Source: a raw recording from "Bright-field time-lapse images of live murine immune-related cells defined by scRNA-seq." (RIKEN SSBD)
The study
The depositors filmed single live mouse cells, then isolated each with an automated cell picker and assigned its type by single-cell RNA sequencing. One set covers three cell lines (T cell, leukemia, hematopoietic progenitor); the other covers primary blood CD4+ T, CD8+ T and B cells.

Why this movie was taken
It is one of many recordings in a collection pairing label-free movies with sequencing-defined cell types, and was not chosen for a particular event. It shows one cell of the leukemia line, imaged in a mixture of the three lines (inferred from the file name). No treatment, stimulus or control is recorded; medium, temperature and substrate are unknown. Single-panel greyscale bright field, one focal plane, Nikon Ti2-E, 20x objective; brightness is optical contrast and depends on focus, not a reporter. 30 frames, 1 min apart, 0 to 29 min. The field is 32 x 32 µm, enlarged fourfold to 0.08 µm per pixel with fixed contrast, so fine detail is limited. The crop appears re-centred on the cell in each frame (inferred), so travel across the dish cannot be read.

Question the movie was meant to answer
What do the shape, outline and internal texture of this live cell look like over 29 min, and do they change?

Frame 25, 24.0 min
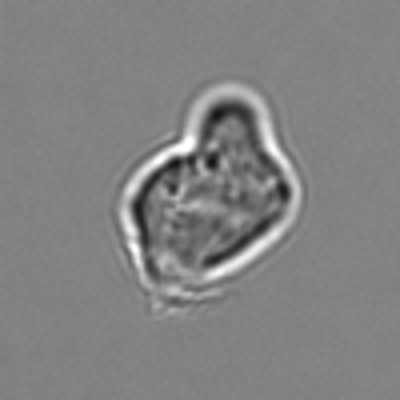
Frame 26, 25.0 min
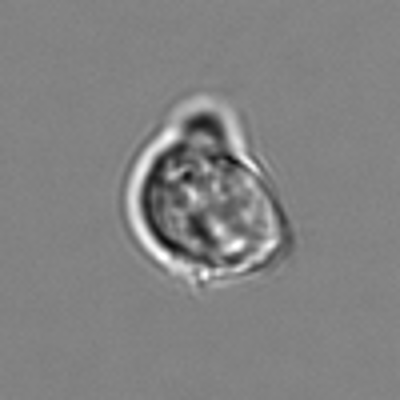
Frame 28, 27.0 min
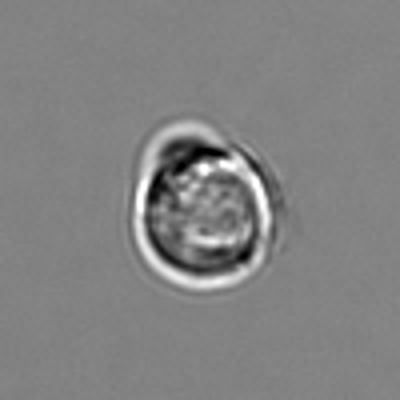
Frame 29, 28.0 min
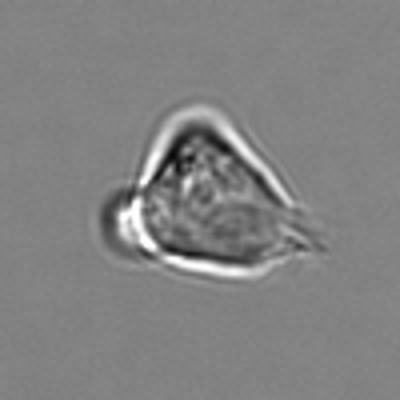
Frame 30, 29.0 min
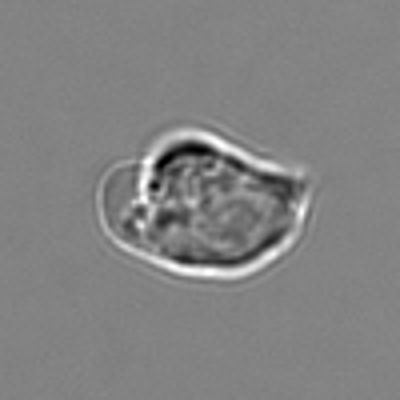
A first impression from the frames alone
A clear lobe fills with granules through one half of its base while the old body edge still crosses the other half. Seen: at 28 min the lobe is blurred with reversed contrast; at 29 min it is a smooth, thin-rimmed, mostly clear dome about 6.5 µm wide. A body edge spans one half of its base, granules lie inside the other half, and on that side its outline runs straight into the cell's flank. Known: blebs form when membrane detaches from cortex or the cortex ruptures, and the old cortex can persist at the base before disassembling. Inference: the cortex may open asymmetrically, so organelles enter by one side; this could steer the lobe into a pseudopod. It is the clearest bleb candidate in the movie, and it arises as the opposite front withdraws. Overlap of two heights could look the same.

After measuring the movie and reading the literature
Clear lobe beside a thicker cell body
In the last frame of the film one mouse leukemia cell has a thin clear lobe with a line across half its base and a few granules by the other half, and one bright-field picture cannot tell a half-open cell cortex from the edge of a thicker body.

What decides this case could not be tested. Telling an old cortex from the edge of a thick body needs labelled actin and membrane in 3D every second or so; this is one bright-field plane per minute, and the lobe is readable in 1 of 30 frames, the last.

What is seen: a crawling mouse leukemia cell has a new lobe on its left, opposite the crumpled tip. In frame 28 there was no lobe on that flank, though the crop is re-centred and the cell may have turned. At 28 min the lobe is out of focus with reversed contrast. At 29 min it is a smooth, mostly clear dome with a thin rim (median +31 grey levels against +91 for the body outline). A bright line of +92 to +121 crosses the upper half of its base, weakens, and becomes irregular lower down. Two or three granules lie just beyond the base on that side. So the still picture is confirmed; filling is not. Granules were seen crossing in no frame.

What the line means is untested. I prefer a step in height between a tall body and a thin lobe, at about 60%. The line's brightness falls within the range of the cell's free outline in 8 of 8 rows, and its dark inner band does so closely in 6 of 8. Two other frames of the same movie, 2 and 4, have a partial line with no clear dome.

Several measurements go against this. The line is about twice as bright as the free outline it continues into above the corner (+54 to +66). Its inner dark band is nearly lost in the two lowest rows. In frame 4 the ridge does not fade cleanly, and in an automatic scan frame 30 did not stand out. The lobe's rim is not seen through the body, so simple overlap is less likely than abutment. An old cortex across half the base therefore keeps about 30%. Bleb or pseudopod cannot be decided either.

The single plane and projection could have produced the half-line, and the one-minute interval hides how it arose. Averaging did not: none was done. Enlargement limits granule detail.

The full arrangement appears in 0 of 5 other movies; two have weaker lookalikes. The claim covers one lobe in one cell.

The nearest paper opened, PMC9037949, already shows an old cortex with a gap at the base of Dictyostelium blebs. What would be new is one-sided entry of organelles that steers the lobe, and this movie does not show it. No paper on the dataset was found.

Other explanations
For the half-line:
(1) Old cortex still present across half the base of a bleb: about 30%. For: a clear smooth dome; granules beyond the base only where the line is weak; the line brighter than the adjoining free outline; no lobe on that flank in frame 28, although the cell may have turned in the re-centred crop. Against: no cortical marker; contrast within the body outline's range; the opening itself was not filmed. Blebs grow and scars clear in seconds to tens of seconds (established knowledge), so 1-min frames miss it. One-sided entry and steering are a further, untested step.
(2) Debris, neighbour or vesicle lying over the cell: under 5%. The outline runs into the flank; no neighbour in frames 27-28.
(3) Noise, saturation or enlargement: under 2% for the lobe and line. Fine granule detail is limited by the 0.32 µm native pixel.
(4) Fold or ruffle at the base: the remainder, not testable.
For the lobe: bleb about 60%, actin-driven pseudopod with a clear zone about 40%; bright field does not separate them.

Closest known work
Nearest opened: PMC9037949, Dictyostelium blebs. The old cortex remains as an 'actin scar' at the base, then disintegrates; gaps in it are seen at nucleation sites with LifeAct and membrane label. Same: old edge at the base with a gap. Differs: labelled, about 1.7 s frames, compressed amoebae; the passages read do not deal with granules entering by one side.
PMC7028084 (opened): Arp3-depleted mouse cytotoxic T cells form spherical blebs first without F-actin, traceable in bright field. Differs: knockdown; no blebs in control T cells; no half-base line in the passages read.
PMC9337749 (opened; passages returned were not on scars or organelles): review of blebs in amoeboid migration.
PMC12699424 (opened; short text): bleb expansion model; its abstract says the old cortex is degraded as a new one forms.
Not opened: PMC6391022, cytoplasm flows into germ-cell blebs; PMC5800805 and PMC4749172, bleb and pseudopod or lamellipodial modes.
Left as new: only one-sided organelle entry that steers the bleb, which this movie does not show.

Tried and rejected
Brightness of the base line as proof of a cortical scar: rejected, it lies within the range of the free outline. The same match as proof of a height edge: also rejected, because the adjoining free outline is only half as bright. Automatic search for interior bright ridges over 30 frames: not usable, it flagged pieces of the outer rim and granules in most frames, and gave 4.0 µm for frame 30 within a range of 1.2-9.0 µm, so it neither singles frame 30 out nor counts half-lines. Granule entry over time: impossible, one readable frame. Area 14 to 23 µm2 as growth: not relied on, frame 29 is defocused and outlines hand drawn. Searches on circus movement, organelles entering blebs and hyaline blebs gave no paper on one-sided granule entry; they cover titles and abstracts only.

